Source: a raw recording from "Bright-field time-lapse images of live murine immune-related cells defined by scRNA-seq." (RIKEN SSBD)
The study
The depositors filmed single live mouse cells, then isolated each with an automated cell picker and profiled it by single-cell RNA sequencing, which gave its type. One set covers three cell lines (T cell, leukemia, hematopoietic progenitor), apparently imaged as a mixture (inferred from the file name); the other covers primary blood CD4+ T, CD8+ T and B cells.

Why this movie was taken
It is one of many recordings pairing a cell's appearance over time with its sequencing-defined type; it was not chosen for any event. This cell was assigned to the T cell line. Greyscale transmitted light, Nikon Ti2-E, 20x objective, one focal plane; no reporter, so brightness is optical contrast and depends on focus. 30 frames, 1 min apart, 0 to 29 min. The field is a 32 x 32 µm crop, enlarged 4x from 100 x 100 pixels (0.08 µm per pixel as shown; original sampling 0.32 µm), with fixed contrast and no frames dropped or averaged. The crop appears re-centred on the cell in each frame (inferred), so travel cannot be read. No treatment or control is recorded; medium, temperature and substrate are unknown.

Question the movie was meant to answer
What do the outline, size and internal bright-field texture of this cell look like over 29 min, and do they change?

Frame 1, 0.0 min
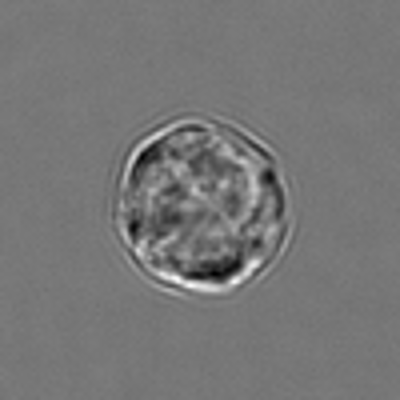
This is a single mouse cell, assigned to the T cell line by its own transcriptome. In such lymphoid lines, a large nucleus usually fills most of the cell, leaving a thin shell of cytoplasm with mitochondria, vesicles and sometimes lipid droplets. Beneath the membrane, an actomyosin cortex sets tension. Where cortex and membrane stay coupled, tension and osmotic balance keep a suspended cell round; local weakening lets blebs bulge out, while actin polymerisation pushes out ruffles or a leading edge. The recording asks how far outline, size and internal texture vary over half an hour in an untreated cell, as a visible counterpart to its expression profile.

At the start the cell is compact and apparently intact, about 14 µm across, large for a resting primary T cell but plausible for a cycling line. It has no uropod or long protrusion, so it is not polarised for migration. Its margin is slightly angular, with a flattened stretch at the upper right where the outer edge turns thin. A curved line runs about 1 to 2.5 µm inside that stretch and the right margin, starting where the thicker rim above breaks off. It could be the edge of the cell body beneath a low cap of lifted membrane or a fold, or the nuclear edge with organelle-bearing cytoplasm outside it; one frame cannot decide. Dense-looking peripheral patches could be organelle clusters or thicker cytoplasm, though focus also shapes their contrast. No condensed chromosomes are evident, favouring interphase.

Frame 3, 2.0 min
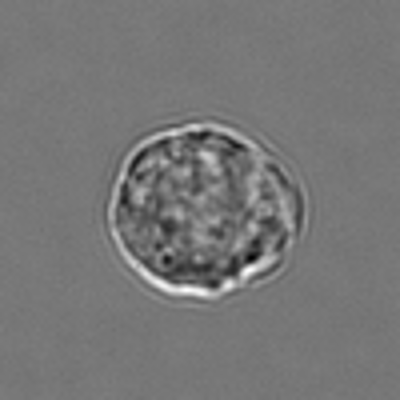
The cell is remodelling its surface within minutes, so its cortex is active and the starting outline was only a passing state. By 1 min the margin has become gently lobed, and a shallow, thin-edged cap already stands beyond a small notch at the upper right. By 2 min most of the margin has rounded up, while the flank beside the formerly flattened stretch bulges as a low cap with a thin inner line beneath it. This fits a low bleb, with membrane lifted off the old cortex by internal pressure, but a broad actin-driven ruffle or fold seen edge-on would look similar, and neither is labelled. The cell is now nearly 2 µm wider than at the start, most of it gained in the first minute, at almost unchanged height. Its projected area rises by about 8%, which flattening or rolling could give without swelling; in zebrafish germ cells, blebs inflate by redistributing cytoplasm at constant cell volume (PMC6391022).

The interior also rearranges: the curved line inside the right margin does not persist at 1 min, which favours a passing surface boundary over a nuclear edge. Organelle movement, cell rolling or a focus change could each reshuffle the texture. A small, round, dark-centred granule near the opposite margin is probably a vesicle or lipid droplet newly in focus.

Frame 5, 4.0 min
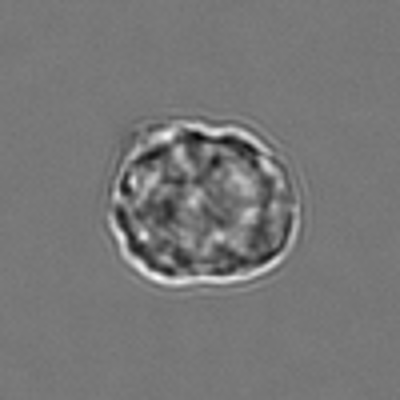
The cell absorbs most of the first bulge into its outline while deforming elsewhere, so surface activity moves around the cortex rather than building a stable front. By 3 min the cap's inner line is harder to separate from the margin, and a small shoulder has appeared on the opposite flank. By 4 min the former cap is a smooth, rounded side, although its edge is still thin beyond a break in the upper-right rim, so a shallow remnant may persist. A faint new fold lies outside the margin at the upper left. In other cells, bleb expansion stops after about 10 to 30 s, then a rebuilt cortex draws the bleb back over 1 to 2 min (PMC4632591); that would fit here, but so would a collapsing ruffle or the cell rolling.

The cell is now about 1 µm shorter across its narrow axis, with shallow dents on the top and bottom margins. Uneven cortical contraction is a likely cause. The dents roughly face each other, but without visible condensed chromosomes or a deepening furrow, they are weak evidence for division.

The round granule is not recognisable after 2 min, so it moved or left focus, and the coarser interior still shows no clear nuclear edge.

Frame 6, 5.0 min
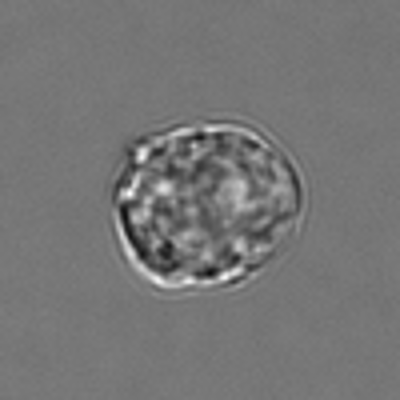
The cortex lets the paired dents go, as expected of passing uneven tension and not of a division furrow: within a minute the top margin has relaxed into a smooth arc, while only a shallow dent remains below. Length and width barely change, at about 15 by 13 µm, so the cell is redistributing its surface without obvious swelling or shrinkage.

Surface activity now appears at two other places. The upper-left fold has become a small angular shoulder with bright granular contrast beneath it. On the lower right, the formerly rounded flank is flatter, and a faint outer edge lies beyond an inner line continuous with the bottom margin. That double edge resembles the first cap and could be a low bleb or a thin ruffle, although a tilt that takes this flank out of focus would also weaken its rim.

Inside, a pale patch persists right of centre amid finer, reshuffled texture. It may lie within the nucleus, but no boundary confirms this.

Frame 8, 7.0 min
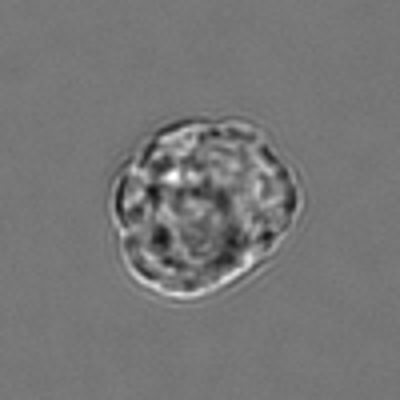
The cortex now deforms at several places at once, giving the cell a scalloped outline. At 6 min one notch indents the lower-right flank, below a bulging right side, while the left margin is still smooth. By 7 min that notch has flattened into a nearly straight edge, and a shallow lobe about 5 µm wide has formed on the left between two pinched points, with another indentation at the top. Such lobes fit cytoplasm pushing against weaker cortex between more contracted or better-anchored stretches, although ruffles or folds remain possible. Because the lower-right double edge is lost within two minutes, it was as short-lived as the first cap.

The cell is about 1 µm taller at a similar width, so its projected area rises slightly; flattening or rolling could do this without swelling.

Inside, a rounded, finer-textured region bordered by dark patches appears below centre. It might be part of the nucleus, or a surface bulge seen face-on. The earlier pale patch is no longer distinct, so it is a poor nuclear landmark.

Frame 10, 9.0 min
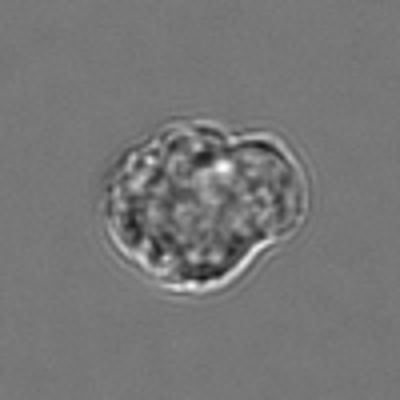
The cell gathers its scattered surface deformations into one broad lobe, lengthening to about 16 µm while narrowing slightly. At 8 min it is diamond-shaped, with a top lobe and a blunter bulge on the right. By 9 min the right side is a rounded lobe set off by a sharp notch above and a concave lower flank, with a neck roughly 9 µm wide. The left lobe has gone, and the top has broken into smaller overlapping caps.

Contraction or stronger anchoring at the neck could be pushing cytoplasm into the lobe. Its granular interior suggests that organelles fill it, unlike a young, clear bleb; only a thin band at its far edge looks clear. This could be early polarisation, but one frame cannot show that it is stable, and rolling could bring an existing bulge into profile. The off-centre neck, without visible condensed chromosomes, does not favour division.

The rounded inner region seen at 7 min is no longer distinct, so it too was an unreliable nuclear landmark.

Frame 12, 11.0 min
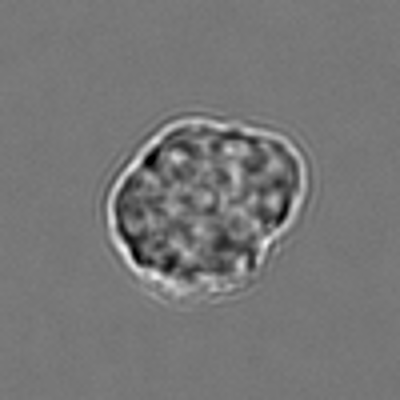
The cell merges its broad right lobe with the body by filling in the notches beside it; the lobe's far edge does not retreat, so this is not a retraction. By 10 min the upper notch is only a shallow dent and the small top caps have merged into one smooth arc. By 11 min that side is a continuous, gently wavy margin. Cytoplasm flowing into a relaxing neck fits this better than contraction beneath the lobe. The long axis holds at about 16.5 µm or slightly more, and projected area rises by about 7 to 9% since 9 min, which flattening or rolling could give without swelling. Loss of the neck, with no front-like edge in its place, weakens the early-polarisation reading, although the cell remains elongated.

The lower-right indentation outlasts its partner: shallow at 10 min, it is a sharper notch at 11 min, perhaps marking a more contracted or better-anchored stretch of cortex. Beside it, the bottom margin becomes a pale, irregular fringe about 1 µm deep, probably ruffles or small blebs, although a tilted, defocused edge could look similar.

The interior is now evenly mottled with small ring-like granules, perhaps vesicles, but a focus shift could contribute, and no nuclear boundary is visible.

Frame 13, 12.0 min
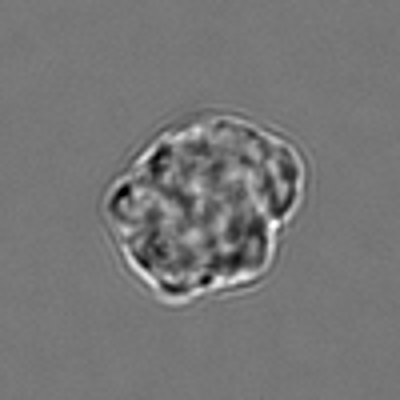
The cortex pinches the cell into separate lobes again, so the smoothing at 11 min was only a pause. A lobe about 5 µm wide now bulges from the left margin, while the right side forms a cap above the lower-right notch. That notch is sharper and lies nearly 2 µm higher on the flank; it may be the same contracted or well-anchored stretch, shifted by cortical flow or rolling.

A pale inner line runs from the notch into the cell behind the cap. It could be the old cortex at a bleb's base or an overlapping membrane fold. Mottled contrast within both lobes suggests that they already contain cytoplasm and organelles, though overlap with the cell body could look similar.

Below, the irregular fringe gives way to a clearer margin with a small blunt lobe, consistent with ruffles or blebs being absorbed, or with that edge returning to focus. Overall size changes little. The ring-like granules are no longer distinct, so they cannot be tracked as individual vesicles.

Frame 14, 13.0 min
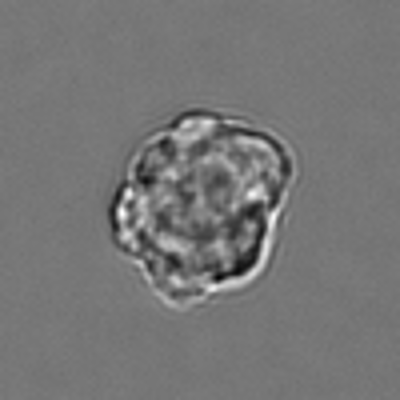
The cell draws in its right cap while new surface bulges out elsewhere, so protrusion again shifts around the cortex without settling into a leading edge. The cap's far edge retreats by about 1 µm and the notch below it opens into a shallow bend above a smoother lower-right flank. Cortical contraction beneath the cap could do this, or the notch could be relaxing. Meanwhile a low cap about 4 µm wide rises from the top, and the left lobe broadens to over 6 µm, with a new indentation separating it from the blunt bottom lobe.

The top cap looks relatively clear, as expected of a young bleb, whereas the left lobe contains granules, probably vesicles or other organelles. The lobes' dark rims contrast with the bright lower-right edge, so these surfaces may lie at different heights, and rolling could contribute.

A finer-textured central region, partly bounded by a dark arc below, might be nucleus, but earlier candidates did not last. The cell is about 1 µm narrower and nearly as much taller, without a rise in projected area, so surface and cytoplasm are being redistributed and not added.

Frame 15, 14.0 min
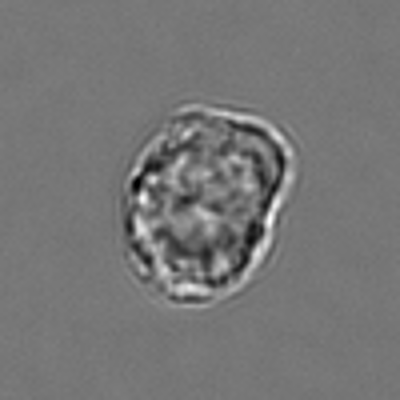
The cell takes its left lobe back into the body within a minute, again showing that cytoplasm-filled lobes are not stable protrusions here. The lobe's pinched edges disappear into a smooth arc, and bright granules remain just beneath it, as expected if organelles flowed back with the cytoplasm. Cortical contraction probably drives this, although rolling could turn the lobe out of profile. The cell is about 1 to 1.4 µm narrower at nearly unchanged height, which makes it the most elongated so far, with its length now 1.3 times its width; thickening out of the plane could account for the narrowing without volume loss.

The top cap has lost its distinct base and merged into the shoulder, while the blunt bottom lobe becomes a low, relatively clear cap about 3.5 µm wide, possibly a new bleb. The right-flank bend persists, suggesting slower cortical relaxation there. A smoother band beneath the upper-right margin may be organelle-poor cytoplasm or a shallow bleb, but the rim's changed contrast points to a tilt or focus shift too.

A dark arc remains below centre, but the texture above it has changed, so it only weakly supports a nuclear edge.

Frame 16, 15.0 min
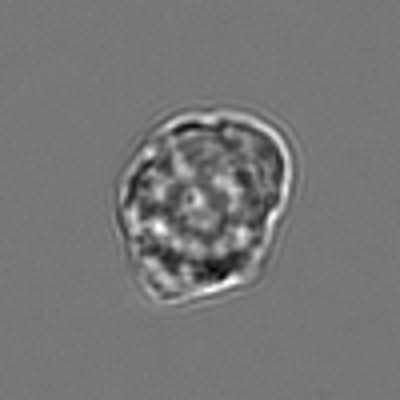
The cell exchanges its rounded lower end for a tauter, angular one: the low bottom cap is gone, and a nearly straight edge about 7 µm long now meets the left flank at a blunt corner. Cortical contraction along that edge, with membrane drawn out or held at the corner, could do this; a fold or local contact with the substrate might too. It is too new to call a uropod. The upper end meanwhile forms a broad dome with only a small dent, and the right-flank bend sharpens slightly, supporting a longer-lived constraint there. Overall dimensions change little, so this is mainly redistribution of surface.

Inside, bright granules form a broken ring about 7 µm across, with a dark band below it. Organelles packed around a nucleus could make this pattern, and the small dark-centred spot within it might be a nucleolus or an overlying vesicle. Because the texture changed so fast, rolling or refocusing is equally plausible, and the ring must persist before it can count as a nuclear landmark.

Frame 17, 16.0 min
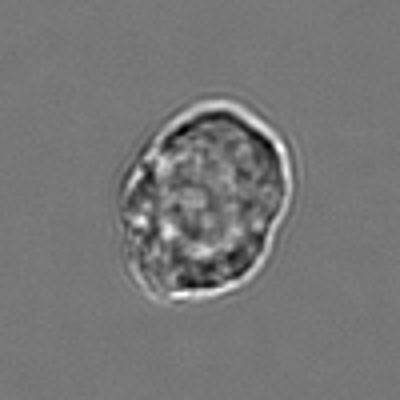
The cell lets its taut lower end relax, so the straight edge and blunt corner were passing states and not the start of a uropod. Within a minute the lower-right edge bows outward and the corner softens into a fainter, partly doubled margin, as expected if cortical tension falls or a fold opens. The top dome loses its dent and rises into a blunter peak, lengthening the cell by nearly 1 µm at similar width. Cytoplasm pushed upward could do this, as could rolling. The right-flank bend survives but is shallower, so its constraint is weakening too.

On the left, a narrow granular strip is now partly set off from the body by a dark inner line and a small upper notch, probably a shallow lobe or overlapping fold.

The lower arc of bright granules and the dark band beneath it persist, modestly supporting organelles packed around a nucleus. The ring's upper part is less distinct and the dark-centred spot is no longer recognisable, which weakens the nucleolus reading.

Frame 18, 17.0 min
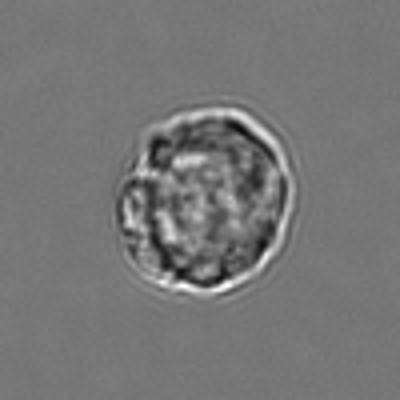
The cell rounds its main body while setting off the left strip as a distinct lobe, which strengthens the earlier lobe-or-fold reading. The upper notch deepens, and a dark inner line now runs along the strip's base toward the bottom margin, marking off a lobe about 3 µm deep and 8 µm long. Cortical contraction along this base could squeeze cytoplasm outward. The lobe's coarse granules suggest that it already holds organelles, although an overlapping fold or rolling could look similar.

Just above the notch, a small squarish shoulder with a dark internal rim appears, perhaps a second bulge or folded membrane. Elsewhere, the top peak sinks and the right-flank bend disappears, so its longer-lived constraint has now released or rolled out of profile. The cell is about 1 µm shorter and slightly wider, consistent with redistribution.

The lower granular arc breaks up, weakening the perinuclear reading, although bright material remains beside the lobe's base.

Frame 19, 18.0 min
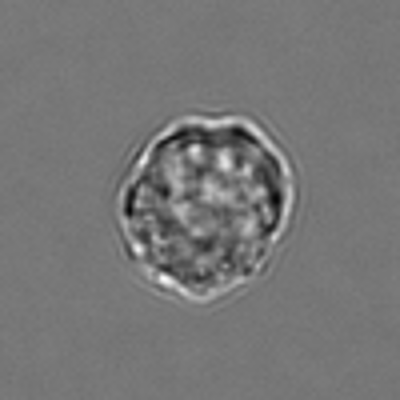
The cell merges the left lobe with its body within a minute by losing the boundary between them, not by pulling the lobe's outer edge inward. The dark line at its base was therefore a passing constriction or fold and not a lasting partition. The notch and squarish shoulder also disappear, leaving a nearly straight upper-left flank, yet at the lobe's level the cell stays about 14 µm wide. A relaxing neck or an unfolding membrane fits this better than cortical contraction dragging the lobe back; rolling would look similar. Lobes have now appeared on this side around 7, 12 and 17 min, perhaps at a recurrently weak stretch of cortex, but rolling prevents confident matching of sites.

Tension now seems to be redistributed along the other axis: a shallow dent forms in the top margin, while the lower end narrows to a blunt point between straighter flanks. Length and width barely change, arguing against general swelling or shrinkage.

Bright granules now lie beneath the top margin, with finer mottling below. The bright material beside the lobe's former base is no longer recognisable, leaving no reliable nuclear landmark.

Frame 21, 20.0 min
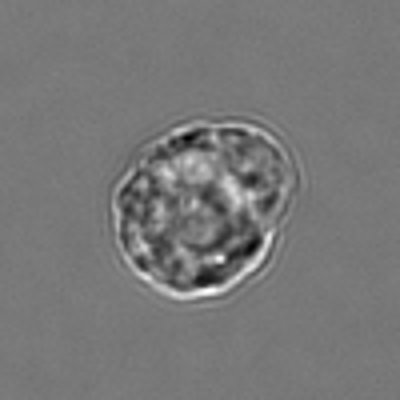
The cell sets off a new lobe at its upper right, repeating the cycle seen on the left side at 17 min but on another stretch of cortex. At 19 min a thin, clear crescent separates the upper-right margin from a parallel inner line, and a notch forms below it. By 20 min a bright internal band runs from that notch to the shallow top dent, marking off a granular lobe about 3.5 µm deep and 9 µm long. Membrane may have lifted first, with organelle-bearing cytoplasm following. However, the outer edge advances little, so a contracting base, an overlapping fold or rolling could also outline existing cytoplasm. The unequal parts and weak top indentation do not favour division.

Meanwhile the pointed lower end rounds into a smooth arc, as expected if tension there evens out, and overall size barely changes. A fine-textured patch bordered by a dark arc below centre is another tentative nuclear candidate, but it must persist to count.

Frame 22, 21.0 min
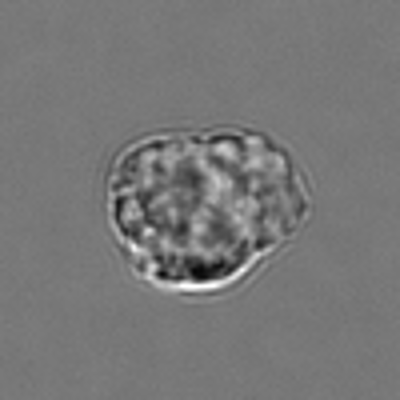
The cell draws its upper-right lobe out into a blunt, tapered end that now points almost directly to the right. The lobe's lower notch opens into a long, shallow concave flank. The long axis stays near 16 µm but swings by roughly 50° within the minute, so the cell has redistributed its contents or turned as a whole; it has not lengthened or clearly swollen. Cortical contraction around the body could push cytoplasm toward this end, though rolling could also turn the lobe into profile. Its granular interior suggests that it holds organelles, while a thin, relatively clear cap beyond an inner line at the tip could be a young bleb or ruffle. The taper alone does not establish migratory polarity.

The opposite side is active too: a small granular bulge with a dark inner rim sits below a slight indentation on the left, and a tiny irregular protrusion appears at the lower left.

The bright band at the lobe's base no longer reaches a notch, weakening the idea of a partition. The fine-textured patch and its arc have not persisted as a nuclear landmark.

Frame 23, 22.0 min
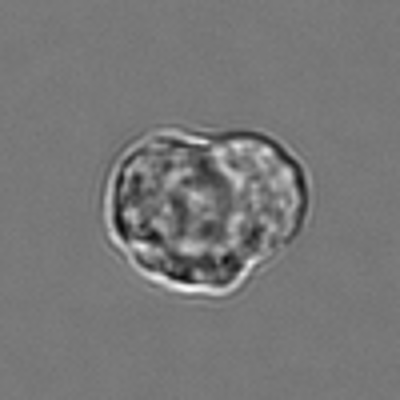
The cell rounds its tapered end into a broad, granular lobe, so the blunt tip was another passing shape and not a migratory pole. The clear cap at the tip is gone, consistent with cytoplasm filling a young bleb or a ruffle collapsing. The lobe is now gripped between a deeper top notch and a sharper lower-right notch about 10 µm apart. Cortical contraction there could hold its base while pressure rounds its far side. A bright band again enters from the top notch, partly reviving the constriction-or-fold reading, but it fades before reaching the lower notch. The lobe's dark rim abruptly meets the body's bright rim, so the two may lie at different heights and rolling could contribute. The wide, uneven neck and lack of visible condensed chromosomes still do not favour division.

Elsewhere, the left bulge smooths away and the tiny lower-left protrusion gives way to a low lobe with a bright-and-dark inner boundary. Overall size barely changes. A broken ring of bright granules appears near the centre, another nuclear candidate that must persist to count.

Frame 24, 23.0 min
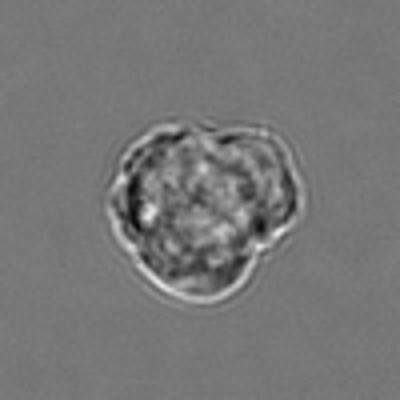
The cell pushes its lower end into a smooth, rounded lobe about 10 µm wide, so the main bulge is now at a different site from the upper right. This lobe lies between a kink on the lower-left flank and the still-sharp lower-right notch, where contracted or well-anchored cortex could form a shoulder. A relatively clear band near its tip resembles freshly lifted membrane, while mottling further in suggests that cytoplasm and organelles fill the rest. The cell is about 1 µm taller and slightly narrower at the same projected area, as expected if contents shift toward the lower end, though rolling would look similar.

The upper-right lobe keeps its lower notch, but its top notch becomes shallower. Its rim now matches the body's, so the height difference inferred at 22 min was transient or reflected tilt or focus.

On the left, a thin crescent lies outside a dark inner band beside a bright granule, suggesting a low bleb or membrane fold. The central granular ring has gone, so that nuclear candidate also fails.

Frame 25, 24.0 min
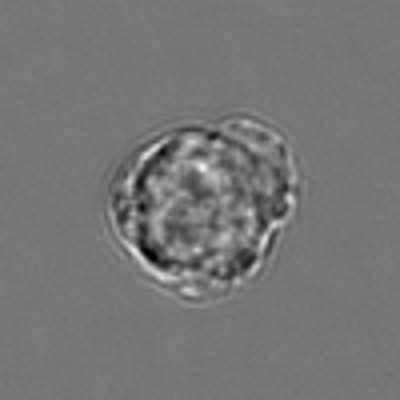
The cell pulls its lobed body into a rounder core about 10 to 11.5 µm across, with shallow surface compartments around it. Stronger or more even cortical contraction could round the core while leaving membrane and some cytoplasm outside. At the upper right, the broad lobe becomes an angular cap about 2 µm deep, set off by a dark inner arc that now runs from the top toward the lower-right notch. This revives the constriction-or-fold reading, although overlap of parts at different heights could also draw the line.

The lower lobe loses its strong, smooth rim. A pale fringe holding a bright granule remains outside a dark inner boundary, as if cortex were reassembling beneath a bleb, or the lobe had tilted out of focus. The left crescent now contains granules, so organelle-bearing cytoplasm has probably entered it. The cell is about half a micrometre narrower at similar height; its projected area falls by about 6%, too little to show volume loss from one focal plane. The rounded core is too large and rim-like to take as a nucleus.

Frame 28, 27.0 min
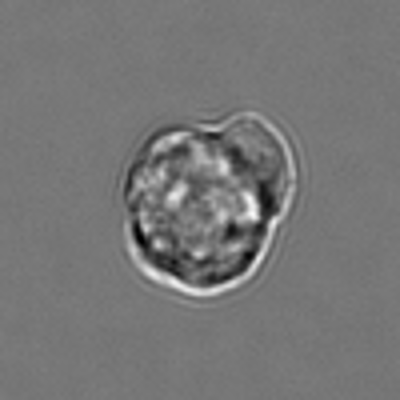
The cell takes its left and lower surface compartments back into the body but keeps the one at the upper right, which then swells into a clear lobe. By 25 min the left crescent has merged into the body and the top is a single arc, while a faint, granular lobe remains at the upper right above the lower-right notch. By 26 min the outline is nearly oval, but an upper-right crescent about 2 µm deep is still set off by a dark inner line, and a bright fringe lies at the lower end. By 27 min the fringe is gone and a smooth lobe about 9 µm wide bulges between renewed notches.

Its interior is paler and less granular than the body or the preceding crescent, as expected if pressure has lifted membrane over weakened cortex before organelles follow; refocusing or rolling could smooth it too. This flank has been set off as a crescent, lobe or cap in every frame since 19 min, so its cortex may stay weak, although its edge shows no steady advance of the kind a leading edge would make.

The cell is about 1 µm narrower than at 24 min but no shorter, and its projected area is unchanged, so this is redistribution. Bright patches surround a fine-textured centre, an unconfirmed nuclear candidate.

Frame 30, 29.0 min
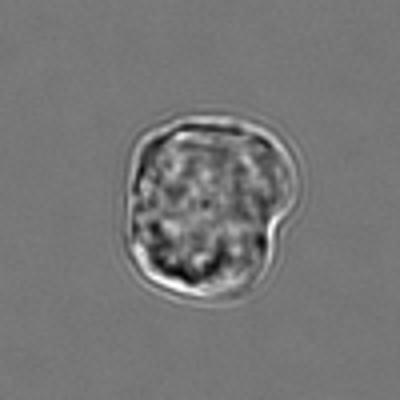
The cell fills its clear upper-right lobe and blends it into the body, with little sign of pulling it back. By 28 min the top of the lobe has flattened by about 0.5 µm and its interior has gained streaks and granules, as expected if organelles follow fluid into a bleb before its cortex reassembles; a focus change could also bring up texture. By 29 min the top notch has merged into one arc, yet the lobe's far edge stays where it was. The lower-right notch instead sharpens, leaving a one-sided shoulder about 2 µm deep; local contraction or anchoring could hold it, though rolling could also change its profile. The bright crescent inside the lobe's base lasts to 28 min and is then gone, so it marked no lasting partition.

A small dark spot sits near the centre at 28 and 29 min, perhaps a nucleolus or a vesicle, but two frames cannot decide.

Over 29 min, outline and texture changed almost every minute while the cell stayed roughly 13 to 17 µm across, with no sustained swelling, lasting polarity or visible division. Recurrent blebbing from an active cortex fits best, although ruffles, folds and rolling remain unexcluded, and untracked focus limits what texture can say about organelles.

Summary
This T-line cell continually reshapes its surface while staying compact. In other cells, actomyosin tension and internal pressure balance across the cortex; where cortex weakens or detaches, membrane bulges within about 10 to 30 s, cytoplasm follows, and a rebuilt cortex pulls the bulge back over 1 to 2 min (PMC4632591). Recurrent blebbing of this kind is the best fit here, but actin and myosin are unlabelled, and at one frame per minute a lobe may be caught only once or twice.

The cell began compact and slightly angular (0 min), carried a low cap on its upper-right side by 1 to 2 min and had mostly absorbed it by 4 min. It became scalloped at 7 min and gathered a broad right lobe at 9 min, which merged with the body by 11 min as its notches filled, without its far edge retreating. A left lobe at 12 to 13 min was drawn in, leaving the cell most elongated at 14 to 16 min, with a briefly taut, angular lower end at 15 min. Another left lobe at 17 min blended into the body by 18 min. From 19 min the upper-right flank was set off in every frame: crescent, lobe, taper (21 min), rounded lobe (22 min), cap (24 min), crescent (26 min) and clear lobe (27 min), which filled and blended in by 29 min. No stable advancing front, division or sustained swelling appeared.

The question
The movie answers it clearly for outline, partly for size and only weakly for internal texture. The outline is rounded but changes almost every minute: compare 0 min (slightly angular), 9 min (lobed), 15 min (angular), 21 min (tapered) and 29 min (notched). The cell is about 15 to 17 µm long and 13 to 14.5 µm wide. Its long axis changes direction, and projected area varies by only about 4 to 5% (standard deviation) without a sustained trend; one focal plane cannot give volume. The interior is mottled and granular throughout, but its pattern is only weakly correlated after one minute (r about 0.14) and not after two, and turning the image in the plane does not restore the match. No nuclear boundary persists. Out-of-plane rolling, focus shifts or organelle movement could each cause this, so texture changes cannot be assigned to organelles. Two other T-line cells in the set also reshape and lose their texture pattern within minutes, so this behaviour is not peculiar to this cell.

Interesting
1. The upper-right flank stays set off from 19 to 29 min while other lobes come and go, often with a notch below it on the right. A persistently weak stretch of cortex, or a contracted and anchored base, could do this. Low to moderate confidence, because indentations occur all around the cell, only modestly more often on the right, and rolling prevents matching sites. Membrane-bound beads plus a myosin reporter, imaged in 3D, would test it.

2. The lobe at 27 min looks clear, then gains granules by 28 min, suggesting that fluid enters before organelles. Moderate confidence for the sequence, low for the mechanism, because its flank already held granules at 25 and 26 min and focus may have changed. Membrane, F-actin and mitochondrial labels imaged every few seconds would separate blebs from ruffles; myosin inhibition should reduce blebs.

3. The lower margin is brighter than the rest in nearly all frames, but the dark band inside it stands out mainly at 0 to 2, 21 and 26 to 29 min. The band is therefore not a fixed dense region. Two other T-line cells lack the same strongly brighter lower side, which argues against a tilt of illumination common to all recordings; local illumination, or a tilt or height difference of this cell, remains possible. Low confidence that it is cellular. Rotating the illumination or sample, or labelling nucleus and organelles, would decide.

